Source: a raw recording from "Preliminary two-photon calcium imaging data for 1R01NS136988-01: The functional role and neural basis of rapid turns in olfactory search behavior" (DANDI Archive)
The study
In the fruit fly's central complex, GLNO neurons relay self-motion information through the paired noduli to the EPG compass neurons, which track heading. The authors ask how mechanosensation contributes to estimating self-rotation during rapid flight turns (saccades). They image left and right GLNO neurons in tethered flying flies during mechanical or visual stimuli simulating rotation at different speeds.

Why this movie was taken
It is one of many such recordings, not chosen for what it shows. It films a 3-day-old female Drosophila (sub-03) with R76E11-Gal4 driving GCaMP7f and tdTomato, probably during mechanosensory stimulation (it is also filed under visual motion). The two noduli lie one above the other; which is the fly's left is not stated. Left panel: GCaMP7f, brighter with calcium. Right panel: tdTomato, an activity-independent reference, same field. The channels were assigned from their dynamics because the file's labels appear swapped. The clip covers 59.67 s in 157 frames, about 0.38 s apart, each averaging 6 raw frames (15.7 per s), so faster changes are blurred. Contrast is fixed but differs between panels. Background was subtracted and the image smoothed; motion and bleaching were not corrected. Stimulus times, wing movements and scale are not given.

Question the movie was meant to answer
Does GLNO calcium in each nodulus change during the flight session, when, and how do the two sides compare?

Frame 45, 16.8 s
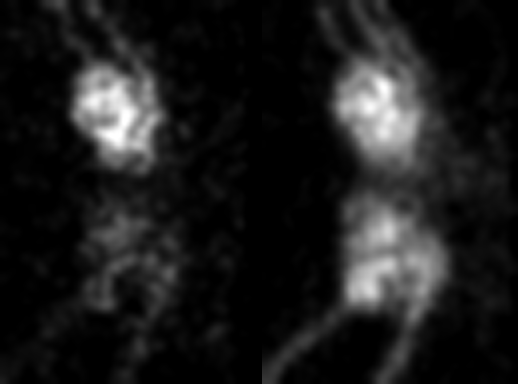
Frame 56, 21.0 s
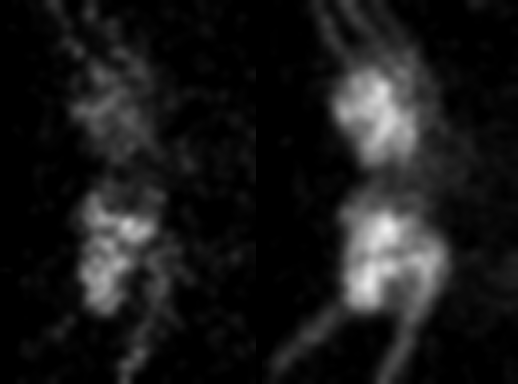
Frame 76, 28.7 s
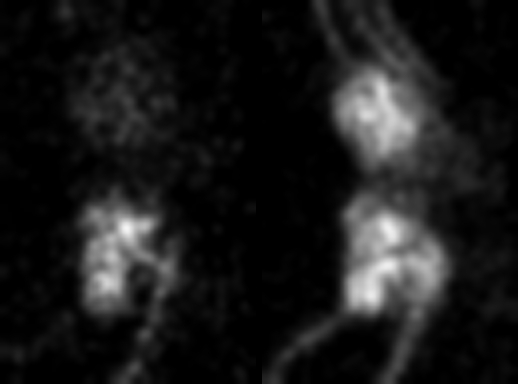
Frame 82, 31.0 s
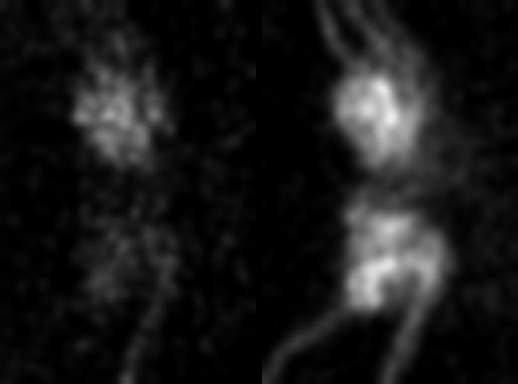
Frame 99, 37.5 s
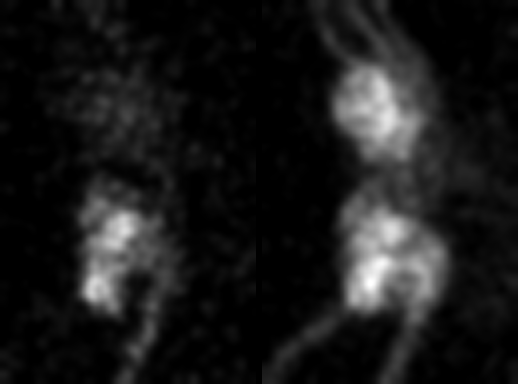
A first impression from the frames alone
Lower side goes quiet without releasing the upper side. Seen: lower GCaMP7f falls to about half at 24.9 to 25.2 s, recovers for one sample, then nears its low level at 26.4 to 26.8 s, yet the upper arbor stays at a faint residue apart from a slight flicker at 27.2 s, when the lower is already recovering. Both sides are also low at 2.7 and 36.3 s. Inference: the circuit is not a simple push-pull or flip-flop; each side needs its own excitatory input, and 'neither side' is a real state, perhaps zero perceived rotation or an interrupted stimulus.

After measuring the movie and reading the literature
Both fly turn-signal sides can dim together briefly
In a flying fruit fly, two paired brain inputs that usually take turns were both dim for under a second while one side paused, as in 7 of 60 deep pauses across six recordings, but the sensor's response and averaging could also produce this, so it does not reveal how the circuit works.

The tests that would settle this could not be run: raw-rate traces, stimulus times and wingstrokes are not in the files. The one substitute that could be run, simulation, came out against excluding push-pull.

GLNO neurons deliver rotation signals to the noduli, where P-EN neurons use them to move the fly's compass. In this flying fly the noduli alternate strongly (r -0.70). What is seen: between 24.9 and 26.8 s the lower side dims in two steps, to about 60% and then under 40% of its preceding brightness, while the upper side stays at its usual residue. At 27.2 s the upper flickers weakly, and by 27.5 s the lower is back. tdTomato, position, background and saturation leave no room for focus or bleaching, though the red channel follows the green slightly.

How common is it? Of 60 deep dips in six movies from five flies, 7 had a silent opponent, at least one in every movie; in 43 the opponent rose to half its range or more. In this movie it is 1 of 9. A stricter rule finds events in 3 of 6 movies. So the ordinary outcome is a swap, and silence on both sides is the exception.

Could the indicator or the averaging have made it? Simple exponential lag does not: deconvolved traces stay low on both sides, and linear or Hill-2 indicators give almost no both-low frames. But a steep Hill-3 indicator makes both sides look dim near a crossover, and with short opposite visits or graded push-pull it yields about 1-2.5 silent dips and a median of 7-14 both-low frames per movie, matching what is observed. Six raw frames per sample could also hide a brief opposite response; the one-sample upper flicker, 5 SD above its neighbours, is compatible with that. The excerpt itself, 60 s of a longer recording, affects only how often it is seen.

Other results also count against the first reader's inference. A constant-sum model fits at least as well as a rectified one in every movie. The opponent tends to rise slightly during non-swap dips in 11 of 12 tests, though only 4 reach nominal significance. Both-low frames are fewer than independence predicts, form no visible cluster, and their number depends on the threshold.

Thus the dimming is real; 'not push-pull', 'its own excitatory input' and 'zero perceived rotation' are untested. Two rectified channels passing near zero rotation remain the slight favourite.

The nearest paper opened, PMC5440168, shows flip-flopping P-EN calcium in the noduli of walking flies, with total P-EN activity roughly constant through zero rotation. What remains new is only a description of brief both-dim GLNO calcium in flight.

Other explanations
1. Push-pull or switch seen through a steep indicator (~40%): near the crossover both sides look dim. For: Hill-3 simulations reproduce the counts; the f72 upper flicker looks like a small release; opponent rises weakly in several movies. Against: at Hill 2 or below it fails; upper at f70-71 (-0.02, 0.04) is a little lower than a cube law would give (~0.09-0.12, inference). The effective steepness in these cells is unknown.
2. A very short opposite visit hidden by the 6-frame average (~10%, overlaps rival 1). For: the f72 flicker, and the raw rate is six times higher. Against: without steepness it gave no silent dips.
3. Motion, focus, bleaching or laser change (~2%): rejected by position, upper tdTomato and the unchanged upper side.
4. A pause in flight or stimulus is a possible cause within the leading account; not testable here.

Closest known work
Nearest: PMC5440168 (opened): P-EN calcium in the two noduli of walking flies shows 'apparent flip-flopping', with left-right difference tracking angular velocity. Same: paired noduli alternate. Differs: P-EN not GLNO, walking not flight; single P-ENs are about half-activated at zero rotation with total activity roughly constant. Left as new: only a description of brief both-dim calcium in GLNO during flight.
PMC9477501 (opened by keyword): connectome; GLNO provide input to P-EN; no GLNO physiology in the passages seen.
PMC7793622 (opened): LNa nodulus inputs are tuned to airflow direction and sign-inverted to P-FN; different cells, non-flying.
PMC10881393 (keyword check only): no mention of GLNO, LNO or noduli.

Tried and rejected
First automatic ROIs mis-split other movies, notably rec_16171171; replaced by activity-clustered ROIs after rigid registration. A separate both-low cluster was looked for by eye and not seen. The first dip count mixed in swaps and its output was truncated; replaced by checks. My earlier reading that an exclusive switch is disfavoured relied on a check, without short opposite visits; a check withdraws it for a Hill-3 indicator. Focus, drift, bleaching and saturation were rejected. rec_16171126 shows some both-high frames (22), but its ROIs touch and mixing is possible.

